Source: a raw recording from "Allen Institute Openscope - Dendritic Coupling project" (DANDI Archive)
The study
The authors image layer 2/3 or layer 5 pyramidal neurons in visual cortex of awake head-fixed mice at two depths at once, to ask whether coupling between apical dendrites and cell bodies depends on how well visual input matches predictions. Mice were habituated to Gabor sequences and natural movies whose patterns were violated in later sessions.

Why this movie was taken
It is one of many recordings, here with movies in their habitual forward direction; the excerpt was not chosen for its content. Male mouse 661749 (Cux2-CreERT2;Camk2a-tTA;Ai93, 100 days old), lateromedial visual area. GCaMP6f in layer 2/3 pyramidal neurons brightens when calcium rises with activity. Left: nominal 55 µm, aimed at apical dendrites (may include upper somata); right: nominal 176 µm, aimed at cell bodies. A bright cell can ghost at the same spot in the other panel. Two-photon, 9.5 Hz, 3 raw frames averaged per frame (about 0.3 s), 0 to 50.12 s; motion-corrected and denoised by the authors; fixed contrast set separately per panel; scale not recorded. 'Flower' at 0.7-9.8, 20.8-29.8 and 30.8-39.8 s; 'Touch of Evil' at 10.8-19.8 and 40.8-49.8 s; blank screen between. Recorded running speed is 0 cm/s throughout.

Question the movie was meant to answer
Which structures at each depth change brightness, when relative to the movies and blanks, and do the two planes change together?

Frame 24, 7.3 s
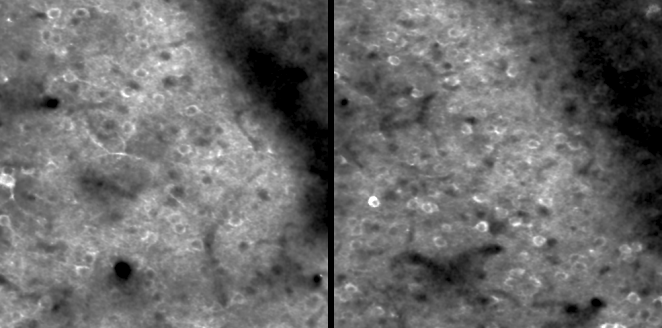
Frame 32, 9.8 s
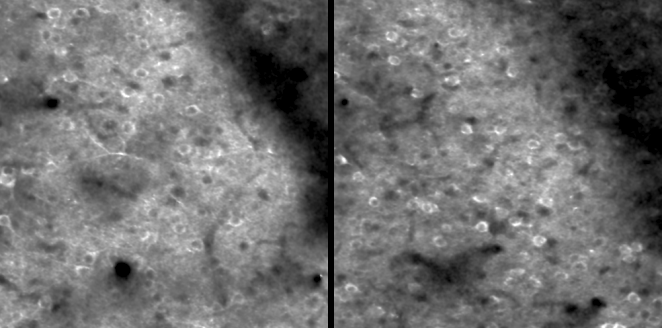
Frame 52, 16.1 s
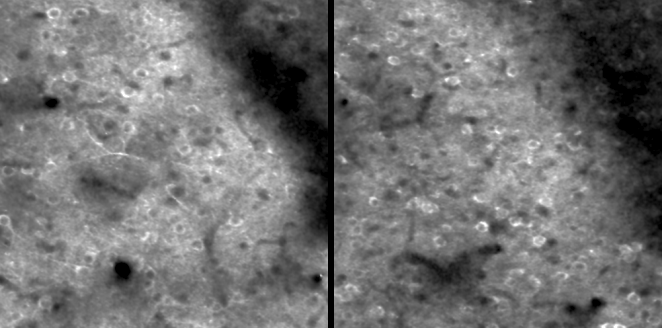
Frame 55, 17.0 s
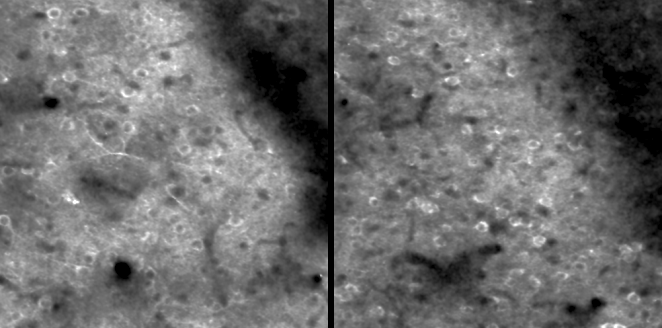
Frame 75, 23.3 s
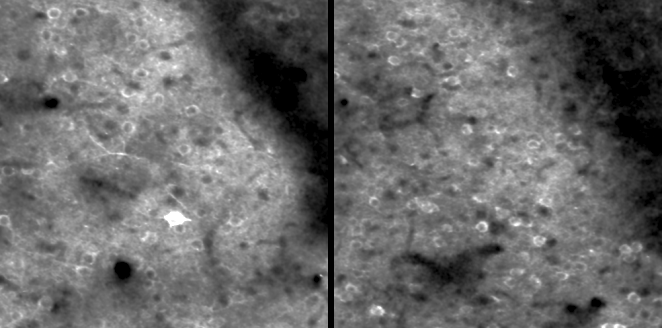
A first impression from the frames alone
A possible soma-apical pair that is active together once and dissociated once. Seen: the small shallow structure brightens at 24.6-25.2 s while the deep soma beneath is active, but is quiet when that soma fires near 4.7 s. Inference: if they belong to one cell, somatic firing reaches the apical dendrite, or the dendrite joins in, only during the event with high neuropil. That would be state-dependent coupling, the quantity this study seeks. The structure looks too bright for the usual ghost, and a fixed ghost should also have appeared at 4.7 s unless the soma was dimmer then. It could equally be a neighbour's dendrite sharing the network event.

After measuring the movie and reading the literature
Apparent dendrite is probably the cell's optical ghost
A spot in the shallow image that seemed to join only one of two firing events of the cell below was in fact faintly present in both, and is most simply explained as optical bleed-through from that cell, so it is not evidence that a dendrite couples to its cell body only sometimes.

The question is whether a layer 2/3 cell's apical dendrite joined its soma in one event and stayed silent in another. The evidence is one pair and two events. The decisive tests, unclipped full-session data, undenoised frames and a z-stack, could not be run.

Seen: a deep soma fires near 4.7 s and at 24.6-25.2 s. A shallow spot less than 2 px away rises by 123, 278 and 117 units in frames 79-81 but 8 and 1 in frames 16-17. Yet it is not silent in the first event: its local peak in frame 16 exceeds all displaced controls (45.8 against a maximum of 23.4), matching a speck visible in the image. Frame 17 is not significant.

The somatic events are also unequal, which display clipping hides: 50 and 39 clipped pixels, then 97, 136 and 97. Estimated amplitudes are about 600 and 470, then 1120, 2040 and 1160; a censored fit gives a smaller contrast. A comparison of conditions therefore confounds state with event size.

The spot is soma-sized, lies within the outline of the soma's brightest lobe, and sits over a dark hole in the resting image. Signals at matched positions are common: here 27 of 29 other deep sites exceed their control median and 11 of 29 are individually significant, 1.5 expected; the four other movies give 18 of 60, 15 of 50, 7 of 18 and 6 of 21. One neighbour shows the same pattern of strong and weak events, 83, 37 and 20 units with falling clipped area. Neuropil peaks elsewhere leave the spot dark.

Against this, 18 of 29 sites here show no individual ghost, some strongly clipped cells have little or none, and brightness did not predict detection in this movie (6 of 14 against 5 of 15). The spot is the largest in the movie, its fraction is not constant, and one estimate, 13% in frame 80, exceeds the matched examples.

I infer crosstalk at about 82%. The cause is untested. Clipping and contrast scaling in this excerpt could have produced the apparent dissociation; averaging three frames and the authors' denoising could have weakened the faint first signal. A separate shallow cell (10%) or a dendrite reached only by larger events (6%) remain possible; the latter would resemble amplitude-dependent attenuation in layer 5 (PMC6974354) rather than state dependence.

Ghost cells are already recognised and filtered in related Allen data (PMC11787536); no paper on this dandiset was found. Nothing new remains beyond a caution that co-located signals need crosstalk correction before coupling is measured.

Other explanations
(a) The cell's own apical dendrite, recruited by the larger somatic event, about 6%. For: the second event is larger; in layer 5 somatic events drop out before the tuft in an amplitude-dependent way (PMC6974354). The brightness relation alone cannot exclude this. Against: soma-sized shape within the soma outline, no process in the median image. It would be amplitude dependence, not state dependence.
(b) A different shallow cell or neurite active at that moment, about 10%. For: it could be invisible at rest; shape match is imperfect (0.77-0.85, best shift 1-5 px); not all bright deep cells ghost. Against: agrees with the soma over frames 79-81 and, faintly, frame 16; otherwise quiet.
(c) Local neuropil, under 1%: correlation with the spot is -0.28 outside events.
(d) State-gated coupling as proposed, about 1%: one pair, two events, unequal somatic brightness, and a faint shallow signal in the 'dissociated' event.

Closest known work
Nearest: PMC11787536 (passages read). Allen two-photon data; crosstalk removed by mask-matching and FastICA and ghost cells filtered, after segmentation. Same: ghost cells are a recognised artefact. Differs: other mice and task, and the passages show no single-cell example. Left as new: nothing beyond one worked example in this dataset.
PMC12956299 (passages read): models and corrects leakage between multiplexed channels; says it must be checked per sample; other hardware.
PMC8599518 (one passage read): reports minimal crosstalk on another dual-path mesoscope.
PMC6974354 (passages read): V1 layer 5; about 40% of somatic events attenuate towards the tuft by amplitude and distance, with no effect of visual stimulation or locomotion on coupling. Differs: layer, sparse labelling, reconstructed cells.
PMC10860604 (passages read): Cux2 mice; somata and dendrites not from the same neurons.

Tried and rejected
Same soma in the next-day movie: the two panels gave different shifts and the deep trace reached only 144 units, so no conclusion. Rim-based brightness: truncated by clipping. Equal-brightness comparison of frame 16 (600 gives 15) with frame 82 (590 gives 5): kept only as weak evidence, since one frame is at onset and the other in decay, and a dendrite can decay faster than a soma. Population ghost map: peaked at or within about 3 px of zero offset in four movies but 6 px away in the V1 movie. Ratios above about 0.2 in other movies not used: deep signals clipped or cells may span both planes. The first version of this report called the spot silent at 4.7 s; a check corrected that.

